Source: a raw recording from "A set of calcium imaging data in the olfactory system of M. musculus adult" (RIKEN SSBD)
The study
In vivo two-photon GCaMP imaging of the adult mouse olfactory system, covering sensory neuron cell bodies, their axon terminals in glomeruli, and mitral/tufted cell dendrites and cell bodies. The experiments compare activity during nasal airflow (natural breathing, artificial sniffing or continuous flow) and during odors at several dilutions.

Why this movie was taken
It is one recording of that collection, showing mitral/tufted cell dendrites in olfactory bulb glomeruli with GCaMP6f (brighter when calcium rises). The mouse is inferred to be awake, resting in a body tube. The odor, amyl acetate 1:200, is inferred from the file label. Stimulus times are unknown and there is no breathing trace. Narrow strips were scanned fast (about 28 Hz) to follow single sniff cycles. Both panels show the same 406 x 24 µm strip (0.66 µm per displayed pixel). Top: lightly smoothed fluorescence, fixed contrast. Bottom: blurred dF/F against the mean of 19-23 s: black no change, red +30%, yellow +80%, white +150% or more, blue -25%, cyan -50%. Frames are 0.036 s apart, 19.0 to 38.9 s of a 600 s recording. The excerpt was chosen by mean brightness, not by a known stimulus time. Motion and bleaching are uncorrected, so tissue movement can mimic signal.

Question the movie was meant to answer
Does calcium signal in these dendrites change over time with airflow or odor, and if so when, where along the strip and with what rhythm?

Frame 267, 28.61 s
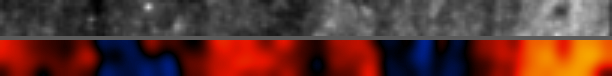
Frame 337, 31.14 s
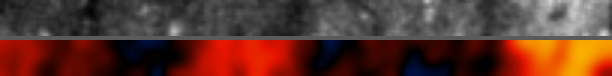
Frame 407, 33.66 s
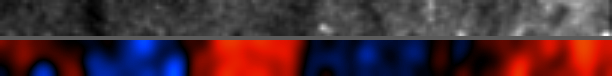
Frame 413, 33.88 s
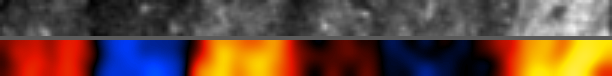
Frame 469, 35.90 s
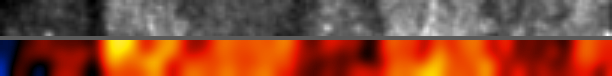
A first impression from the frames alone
Two spatially interleaved glomerular groups trade activity, on the scale of seconds and possibly of single cycles. Seen: the first glomerulus and its partner sit at or below their means while central and far-end dendrites are high (28.07, 28.61, 29.76, 30.92, 32.62, 33.88, 34.89 s). Before 25 s and after about 35.2 s the pair fires together. Later the centre tends to oppose the pair: centre falls as the pair jumps between 37.13 and 37.20 s, stays low at 37.71 s, and is high at 38.29 s when the pair is low. Members are not neighbours, because the quiet burst glomerulus lies between them. Exceptions exist (29.18, 35.43 and 36.01 s have both groups raised), so this is a bias and not strict exclusion. Established: sensory drive is glomerulus-specific, and short-axon and periglomerular cells can inhibit between glomeruli. Inference: the groups could prefer different sniff phases or stimuli (airflow versus odor), or compete through inhibition. My notes dismissed only far-end opposition before 25.2 s; they did not test this later central-pair relation.

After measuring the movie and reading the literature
One odor-driven patch pulses before its neighbors
In one recording from a mouse's smell center, one patch that lit up during a probable odor peaked about 70 ms before a pair of rhythmically pulsing patches in 22 of 24 cycles, which looks like a known difference in breath timing, although breathing was not recorded and a contest between patches was not tested.

What cannot be tested comes first: there is no breathing trace, stimulus time, inhibitory block or second movie. This is one animal and one event. Rhythm as sniffing, event as odor, and any cause are inferences.

The first reader saw two interleaved groups of glomeruli 'trading' activity. The stills are read correctly, but the traces tell a narrower story. At 25.15-25.25 s every region steps up, including the pair. The far end and left end stay raised until about 35 s, as a 10 s odor pulse would do. The first glomerulus and its partner pulse together throughout (fast r 0.69, 0.80, 0.95), at 1.5, 2.5 and 3.5 Hz.

The pair is not suppressed while others are high: its troughs and median match or exceed those before. Blue frames are ordinary gaps between pulses, exaggerated by a baseline that includes bursts. The centre climbs while the pair stays flat, and their overall correlation is about -0.1. A negative relation does appear within 28-35.1 s (raw -0.33 and -0.40), mostly in the later half. After 35.25 s it is at chance, and tissue moved at two cited moments. The slow far-end/pair exchange is one transition.

What survives is timing. During the event the far end peaks before the pair in 22 of 24 cycles, median 72 ms; unfiltered, 21 of 22; by upstroke, 23 of 26; in all six sub-regions. The left end leads by one frame in 24 of 24, yet is simultaneous outside the event. The centre leads in only 14 of 24, so the claim covers the far end, not an 'odor group'. Outside the event the far end's lead is weak (5 of 9, 7 of 9).

One loose end goes against simple independent drive: outside the event the far end dips at pair peaks in 17 of 18 cycles, also after motion regression, but not during it (10 of 24). Phase difference, airflow-linked suppression or inhibition could each do this. Larger pair pulses did not give deeper dips, a weak test.

The nearest paper I opened reports varied inhalation-linked latencies and clean-air suppression in output neurons. Others describe preferred sniff phases, sniff bursts after odor and suppression mostly inherited from input. The probable source, by its title, concerns airflow phase coding; I could not read it. Only this particular example is left as new. The excerpt was picked by brightness, so how often this happens is unknown. A breathing trace and the full 600 s would settle phase; a local GABA block would test inhibition.

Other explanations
1. Lateral inhibition between groups: about 15% as main cause, untested. For: F dips at pair peaks in 17 of 18 cycles outside the event; C opposes the pair in 28-35.1 s; pair rises as F decays, once. Against: no dip in 24 event cycles on average (10/24 negative); larger pair peaks do not deepen dips (Spearman +0.35, +0.30, -0.02, all n.s., low power); pair not lowered while C and F are high.
2. Tissue motion or focus: about 10%. Displacement about +/-3 px (2 um); registration collapses near 35.8 and 37.7-38.1 s. Motion explains 42% of fast variance in G1 and 34% in F before the event, 2% and 17% during 28-35.1 s, 40% in C, up to 84% in B. F's lead and dips survive regression or masking of poor frames. The C-pair relation is less secure.
3. Display baseline: the 19-23 s mean includes G1 bursts, so normal troughs look blue. It very likely produces much of the 'suppressed' look in the colour panel but not a lag.
4. Indicator kinetics: GCaMP shape could alter peak time. The lead persists for steepest upstrokes (23 of 26), which weakens but does not exclude this.

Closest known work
Nearest opened: PMC6597857 (passages read). Same: inhalation-linked M/T activity with varied latencies, and suppression linked to inhaling clean air in some cells. Differs: artificial inhalation, anatomically defined cells, not neighbouring glomeruli compared cycle by cycle in an awake mouse. Left as new: only this example, with F ahead in 22 of 24 cycles and F dips in 17 of 18 cycles outside the event.
PMC7378796 (passages read): sniff-locked GCaMP6f in terminals and output neurons with preferred phases, awake and anesthetized; no such pair comparison in the passages read.
PMC8059884 (passages read): suppressive M/T calcium responses nearly always come with reduced glutamate input, little evidence for lateral inhibition; different protocol.
PMC3610170 (passages read): awake M/T signals vary with sniffing; sniff bursts at offset mimic responses. Resembles the rise near 35.2 s.
PMC13116878 (passages read): airflow shapes glomerulus-specific basal activity; slow measure.
PMC11908152, PMC6367436 (search openings only, not opened): interglomerular normalization; sparse lateral inhibition.
Iwata et al. 2017 (no PMC id found, not opened): probably these data.

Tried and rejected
- Duplicates: none found. First motion script failed; replaced by brute-force matching that recovered imposed shifts.
- My first lag measure took only preceding F peaks, so was positive by construction; replaced by signed lags. Its phase concentration (R = 0.81 during) was only 0.52 before and after (p about 0.09).
- Grouping C, F and L as one early 'odor group': rejected, C leads in only 14 of 24 cycles and L by one frame.
- Pure airflow identity of the pair: weakened by its onset step.
- Slow centre-pair trade: depends on window. Post-35.25 s opposition: chance.
- Dose relation for inhibition and lowered pair troughs: not seen, low power.
- Dips at pair peaks in C during the event: 16/24, shift rank 0.12, not distinguishable.
- Could processing have made it? The excerpt was chosen by brightness, so it selects the event and its contrast. The colour panel's baseline and blur exaggerate 'suppression'. Light smoothing and my band filter could shape peaks, but unfiltered (apart from 0.7-frame smoothing) counts agree (21 of 22). A lag of two frames is coarse at 36 ms sampling. Strip averaging could mix tissue, but 6 of 6 F sub-regions agree. Cycles are not independent animals; sign-test and shift P values are approximate and many comparisons were made.

